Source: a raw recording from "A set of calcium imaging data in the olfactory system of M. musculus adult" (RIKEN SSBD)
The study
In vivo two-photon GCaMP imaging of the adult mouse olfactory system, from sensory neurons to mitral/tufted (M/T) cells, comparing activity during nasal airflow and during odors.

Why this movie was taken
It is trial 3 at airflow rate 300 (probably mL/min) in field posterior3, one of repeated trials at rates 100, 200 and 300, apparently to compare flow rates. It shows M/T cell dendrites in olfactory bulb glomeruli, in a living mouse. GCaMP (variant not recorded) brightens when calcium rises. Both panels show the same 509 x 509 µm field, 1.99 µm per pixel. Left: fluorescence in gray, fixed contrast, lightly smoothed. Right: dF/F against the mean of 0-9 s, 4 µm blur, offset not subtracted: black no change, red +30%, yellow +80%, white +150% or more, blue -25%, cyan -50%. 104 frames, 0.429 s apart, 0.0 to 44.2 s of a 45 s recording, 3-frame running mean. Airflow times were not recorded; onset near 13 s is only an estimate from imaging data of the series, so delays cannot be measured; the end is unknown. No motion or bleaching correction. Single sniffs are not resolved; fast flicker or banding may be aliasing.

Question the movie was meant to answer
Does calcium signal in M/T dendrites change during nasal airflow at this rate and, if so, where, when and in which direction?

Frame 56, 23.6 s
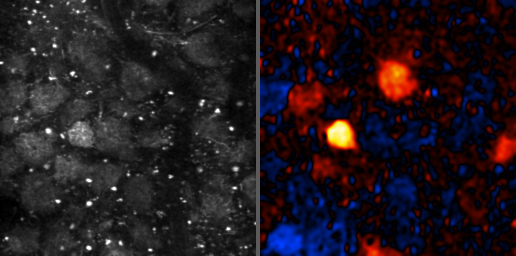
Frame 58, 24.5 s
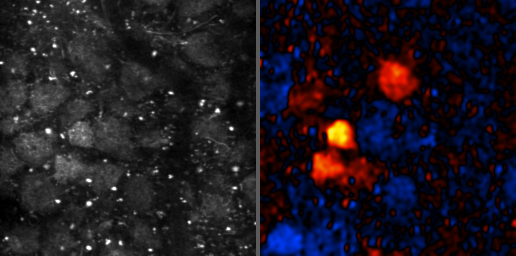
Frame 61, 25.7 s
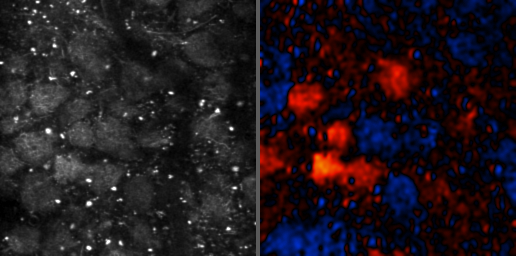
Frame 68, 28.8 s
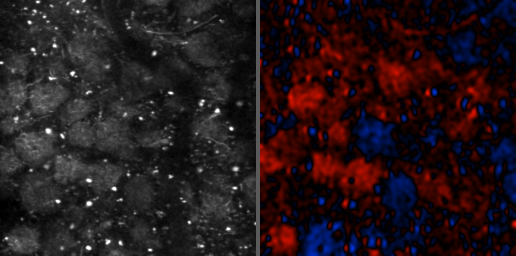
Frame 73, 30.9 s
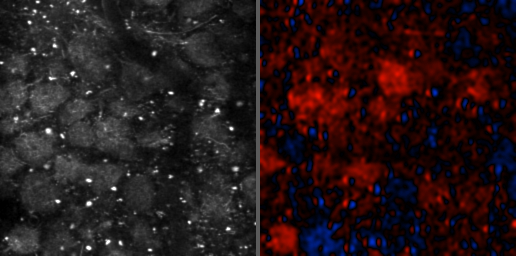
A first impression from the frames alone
A second group of glomeruli takes over as the main response collapses. Frames: the glomerulus below the small one rises from about +10% at 23.6 s to about +35% by 24.5 s. Its partner follows more slowly and peaks near 27.9 s, and the edge patch turns from slightly suppressed to about +20%. The small glomerulus falls from about +130% to +25% over the same period. My notes record the same timing in five other trials at three rates. Inference: a receptor-specific offset response, or release from inhibition exerted by the strong glomeruli. The partner's later peak suggests more than one process. GCaMP decay cannot create a late rise.

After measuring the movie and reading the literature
Some smell-map units light up when airflow stops
In one living mouse, a few olfactory-bulb units brightened about ten seconds after the first airflow response, probably as the flow ended, in six of six trials; one of them rose about as much at low flow, when its strong neighbour had already faded.

What is missing comes first. Flow times were not logged, no trial had another flow duration or no flow, and sensory input was not imaged. That this is a response to flow end, and where it arises, is therefore inferred. Everything comes from one field, probably one mouse.

The observation itself holds. The glomerulus below the small strong one stays near +4% until 23.2 s and then climbs to +54% by 24.5 s and +58% by 24.9 s. Its partner rises slowly and peaks at 27.9 s; the edge patch goes from about -11% to +29%. All three rise in six of six trials at three flow rates, with half-rise of the first between 23.83 and 24.01 s every time. A patch to the right joins in six of six. Bright puncta hardly change, drift is smooth, and the field average is at its lowest just as the main glomerulus peaks. With the surround's change removed, its step is +33 to +47, smaller than the raw +41 to +65 but far above noise. The 3-frame running mean blurs timing by about 0.4 s; it cannot make a rise that lasts seconds.

The reader offered a receptor-specific offset response or release from inhibition by strong glomeruli. For the main glomerulus the flow series speaks against the second in its simple form. At rate 100 (two trials) the strong neighbour stands at about +65% and loses about 50 points; at 200 and 300 (four trials) it stands at about +200% and loses 150-180. The late step is about the same: +36 to +47 against +33 to +40, surround-corrected. For the edge patch and the right-hand patch the measurement goes the other way. They are suppressed during flow, and their corrected steps are smaller at rate 100 (+12 against +20 to +30; +9 against +16 to +21). Release from inhibition remains open for them, and saturated or distant inhibition remains open for all.

The best explanation is an airflow-off response, probably from the glomerulus's own input, about 50%. A stereotyped valve, odor or breathing transient at shut-off is not excluded. Published support for input origin is indirect: suppressed output usually mirrored reduced glutamate input.

The likely source paper could not be read, so whether it plots this is unknown. The nearest opened paper found receptor-axon glomeruli in the lateral mouse bulb responding to post-stimulus pressure change in clean air. OFF cells for odors are known in the juxtaglomerular layer, and decrement-preferring mitral/tufted cells are known. What is left as new is modest: the same kind of response in output dendrites beside ON glomeruli, with a size in one glomerulus that does not scale with flow rate. Varying flow duration and imaging glutamate input would decide it.

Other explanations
1. Release from inhibition exerted by S or the other strong ON glomeruli (reader's second option). For A about 12%: its step does not shrink when S's activity and drop are about three times smaller (2 trials versus 4), its rise starts at or before S's main fall (GCaMP decay and the 3-frame mean blur order), and A is not below baseline beforehand (+1 to +6%, corrected +2 to +4%). For E and the x185,y188 patch about 35%: they are suppressed during flow and their corrected steps are smaller at rate 100.

2. Release from inhibition common to all rates (granule or periglomerular cells driven outside the field, or saturated inhibition), about 23%. For: the lower-left glomerulus is suppressed by 29-39% in 6 of 6 at every rate and recovers later (starts 24.5-24.9 s). Against: A shows no suppression, though a low baseline could hide it.

3. Stereotyped valve transient, odor trace, flow reversal or first breath at shut-off, about 10%. For: no flow or respiration record; PMC3610170 reports apparent offset responses from sniff bursts in awake mice. Against: same-frame repeat in 6 of 6 makes random sniffs unlikely.

4. Delayed onset response with fixed 10 s latency, under 5%; needs other durations to exclude. The simultaneous fall of S argues against it.

5. Motion, focus, bleaching, display baseline, averaging or neuropil bleed, under 3% for A. For the weaker members surround light contributes up to over half of the raw step at rate 100.

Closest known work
- PMC6768483 (opened), nearest. Same: mouse glomeruli, clean air, a subset responds to an airflow or pressure change after the stimulus. Differs: receptor-axon GCaMP, lateral bulb (ventral part), response to vacuum onset / pressure drop at the odor tube; dorsal bulb gave only mild suppression. Left as new: the same kind of response in M/T dendrites next to ON glomeruli, near the probable end of a 10 s nasal flow, with a size in one glomerulus that does not scale with flow rate.
- PMC3578271 (opened). Same: mouse bulb, two-photon OFF responses, proven by varying duration. Differs: odor, juxtaglomerular cells.
- PMC6397952 (opened). Same: M/T cells that respond to decrements. Differs: odor concentration with total flow constant, spikes.
- PMC8059884 (opened). M/T suppression usually mirrored in glutamate input; odor.
- PMC3610170 (opened). Apparent odor-offset responses through sniff bursts in awake mice.
- PMC13116878 (opened), PMC12506969 (opened). Airflow effects in the bulb; no flow-offset glomerular response in the passages read.
- PMC8691435 (opened). Honey bee glomerular excitation and inhibition by clean air; offset not found in the passages read.
- PMC8127944, PMC11908152, PMC4219419, PMC8275716: opened, nothing on airflow offset in the passages searched.
- PMC6596515 (Wu 2017, airflow patterns in the bulb): not in the open collection; could contain it.

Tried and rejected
- Motion or focus change at 24 s: rejected.
- Neuropil bleed: rejected for A (corrected step +33 to +47). 'Surround subtraction enlarges the step' is withdrawn: it came from the denominator in a check and is reversed in a check.
- 'OFF response as large or larger at low flow': narrowed. A's raw step is slightly larger at 100 (+53 to +65 versus +41 to +54) but the corrected one is about equal; E and the x185,y188 patch are smaller once corrected.
- 'More of the field joins at low flow' (29-37% versus 8-13% of area): withdrawn as biology; at rate 100 the diffuse ON signal is no longer falling and the whole field shifts upward.
- Low-rate patch at x65, y215 as an extra OFF glomerulus: raw +19 to +20, surround-subtracted +5 to +11; not claimed. Upper patches at x172,y70 and x122,y108 vary with trial and correction; not claimed.
- Correlation of S drop with A step (r = -0.76, n = 6): confounded with rate, not used as evidence.
- Averaging: the 3-frame mean can spread an event by about 0.43 s each way, so A-before-S order and sub-frame timing are not claimed; it cannot create a rise that lasts seconds. dF/F uses 0-9 s as baseline, and the rise is present in the gray panel from which all numbers here come.

